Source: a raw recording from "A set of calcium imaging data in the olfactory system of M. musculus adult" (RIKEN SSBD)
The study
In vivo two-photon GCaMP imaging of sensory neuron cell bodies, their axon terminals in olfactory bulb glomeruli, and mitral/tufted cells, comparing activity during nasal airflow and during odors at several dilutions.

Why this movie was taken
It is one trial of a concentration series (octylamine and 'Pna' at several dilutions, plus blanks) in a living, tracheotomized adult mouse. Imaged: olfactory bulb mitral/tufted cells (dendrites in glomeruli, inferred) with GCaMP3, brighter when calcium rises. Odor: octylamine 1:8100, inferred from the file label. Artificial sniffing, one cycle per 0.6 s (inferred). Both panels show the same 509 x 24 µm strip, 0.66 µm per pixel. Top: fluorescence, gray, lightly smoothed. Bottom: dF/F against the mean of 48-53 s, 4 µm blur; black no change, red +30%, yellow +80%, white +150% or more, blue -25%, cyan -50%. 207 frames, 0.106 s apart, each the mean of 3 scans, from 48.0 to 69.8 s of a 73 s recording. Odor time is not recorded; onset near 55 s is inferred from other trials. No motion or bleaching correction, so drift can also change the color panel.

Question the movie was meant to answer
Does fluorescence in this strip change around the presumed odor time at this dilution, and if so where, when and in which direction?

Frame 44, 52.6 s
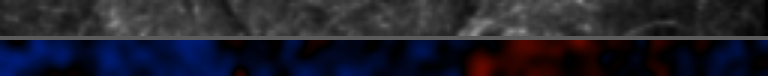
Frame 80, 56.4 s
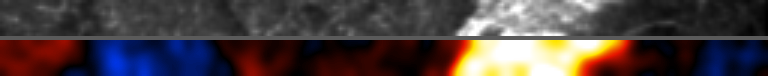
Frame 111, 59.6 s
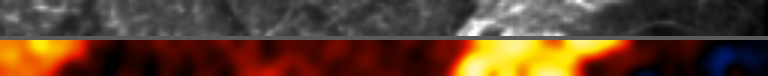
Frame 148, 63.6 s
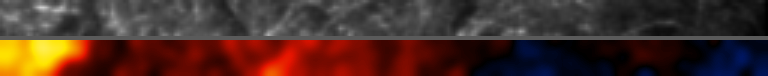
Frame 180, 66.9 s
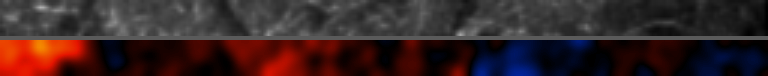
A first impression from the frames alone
The brightest process stays suppressed long after its glomerulus recovers, for about as long as the adjacent late responder is active. At odor onset the whole glomerulus loses calcium signal. From about 57.9 s the deficit shrinks toward a small patch at the brightest process. That patch is still below baseline at 61.0, 61.7, 62.3 and 62.9 s, and weakly at 66.0 and 66.9 s, when the rest of the glomerulus is near or above baseline. In the fluorescence panel the process dims during odor and is bright again by about 67.9-68.5 s, when the late responder next to it has nearly shut off. One element, perhaps a tonically active tufted cell, may be under local inhibition from the late responder. That would be a second, slower suppression distinct from the transient onset dip. A small focal shift of a very bright thin process would also lower its dF/F, so this is inference.

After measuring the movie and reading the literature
Brightest dendrite rebounds less than its glomerulus
In one olfactory glomerulus of one mouse, the brightest dendrite recovered after the odor dip but fell about 5-20% short of the structures around it late in all four odor trials and not in the blank; why is untested, and the shortfall did not consistently follow the neighboring glomerulus.

The first reader saw the brightest resting process of a briefly suppressed glomerulus stay dark for about as long as the late responder next to it was active, and suggested local inhibition. A lag is there; sustained suppression is not; the cause is untested.

What cannot be tested here: there is no second color, no receptor block, no repeat of any stimulus, and only one process in one field.

What is seen. After the onset dip the process rebounds with its glomerulus. From 60 to 66 s it averages +3 to +7% above its own baseline, and only 37% of frames at 61-67.3 s are below zero. Its swing from trough to rebound is 28.0%, against 30.6% for the glomerulus. Yet it stays 7-16 points behind the glomerulus. The dark spot in single color frames is this relative lag showing through in dim phases of the strip.

Part of the lag is brightness. Bright structures lose more at onset, and at 55.3-57.5 s the process is where a line through the rest of the glomerulus puts it in 3 of 4 odor trials. Later it falls short of that line: -13.9% of F at 62-64 s here. At 64-66 s it is below every comparison patch in 4 of 4 odor trials and not in the blank. In sniff windows, 14, 16, 13 and 21 of 22 are below the trial's own baseline minimum, against 1 of 22 in the blank.

Is the neighbor responsible? In this trial alone it could be: the corrected shortfall follows the neighbor by 3 sniffs at r=-0.91. My earlier argument that the deficit starts before the neighbor fails after this correction. But the best delay differs in every odor trial (3, 11, -3, 2 sniffs). In dilute 'Pna' the shortfall starts earlier than the neighbor and outlasts it. In stronger octylamine it is largest as the neighbor declines. At zero lag it goes more with the glomerulus's own rebound in 4 of 4, though the fit partly favors that. The reading is unsupported, not excluded (about 12%).

Counting against biology: the blank process sags to -10 to -13%, some pre-odor and blank windows also fail the patch test, and at 62-64 s two odor trials are within the patch range. Odor-locked focus change remains open.

Best reading (about 55%): one or a few dendrites that rebound less than their glomerulus. Diversity among sister mitral/tufted cells is known (PMC5890244); what is left is one small example. The source paper could not be read.

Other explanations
1. Inhibition from the late responder (first reader), about 12%; not excluded.
For: in this trial the brightness-corrected shortfall reaches half size at 61.6 s, after the neighbor (58.4 s), and correlates at r=-0.91 when delayed by 3 sniffs. At zero lag it correlates in all four odor trials (r=-0.50, -0.13, -0.57, -0.46; pooled -0.30); circular shifts match or beat this in 24%, 53%, 0% and 12% of cases. Uncorrected r is -0.63.
Against: the best delay is inconsistent (3, 11, -3, 2 sniffs) and was chosen after the fact. In 'Pna' 1:8100 the shortfall is half complete at 56.5 s, before the neighbor (57.8 s), and is still -7 to -9% when the neighbor is at 0. In Oca 1:900 it is -4 to -7% at the neighbor's plateau and -15 to -23% as the neighbor declines. A model with glomerulus and time gains nothing from the neighbor in this trial (R2 0.977 both; coefficient +0.005); the coefficient is slightly negative in the other odor trials (-0.046, -0.009, -0.004) and R2 rises only in Oca 1:900, 0.986 to 0.990.

2. Bleaching, slow drift or odor-locked focus or blood-volume change, about 23%.
For: the blank sag above; loss of contrast in the blank (slope 0.83-0.90).
Against: the blank residual averages +0.4% after 55.3 s, against -4.7 to -9.9% with odor; no paired adjacent gain at 62-64 s.

3. Diffuse glow or nonlinear scaling at the bright end, about 10%.
For: positive intercepts of the fit.
Against: the top 5% of other pixels are at +17.1% when the process is at +6.2% (62-66 s). In 'Pna' 1:8100 those pixels also lag (+2.4 against +9.8%), which favors this rival there.

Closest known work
Nearest: PMC5890244 (opened, passages read). Sister M/T cells of the M72 glomerulus in awake mice show temporally diverse, concentration-dependent excitation and inhibition. Same: elements of one glomerulus differ in suppression and time course. Different: extracellular recording of identified sister cells, not dendrites in a tuft. Left as new: only an example seen as one bright process inside a tuft.

PMC8059884 (opened, passages read): suppressed calcium in M/T tufts nearly always comes with suppressed glutamate input, with little evidence for lateral or feedforward inhibition. Different: compares signals within a glomerulus, not one process with its surround.

PMC6367436 (opened, passages read): strong lateral inhibition is sparse (about 5% of surrounding glomeruli), does not fall with distance up to 1 mm, and nearby neurons differ. Adjacency therefore does not argue for inhibition. Different: spiking with optogenetic spots.

PMC11908152 (opened, passages read): odor suppression of whole M/T glomeruli; no single process in what I read.

PMC6597857, PMC3610170, PMC4219419: search abstracts only, not opened.

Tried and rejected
- My own first timing argument (deficit starts 3 s before the neighbor) is withdrawn: that early deficit is the brightness effect. The corrected shortfall starts after the neighbor in this trial.
- My first reading of a lasting step from odor onset is also withdrawn: the residual at 55.3-57.5 s is -0.3, +0.5, +0.1% in three odor trials and -5.3% only in 'Pna' 1:8100.
- The patch test has pre-odor failures, so I added a per-sniff comparison with each trial's own baseline.
- In-plane motion, detector offset, clipping and ROI placement: do not explain the shortfall. Phase correlation crashed in a check and gave no within-movie result.
- Display processing: frames are means of 3 scans, lightly smoothed, 8 bit. Averaging cannot make a seconds-long, odor-only difference; the 4 um color blur and fixed baseline can make a relative lag look like absolute suppression in single frames. The excerpt ends at 69.8 s, so full recovery cannot be judged.
- Not possible: focus control, pharmacology, trial repeats, sniff-phase trace.

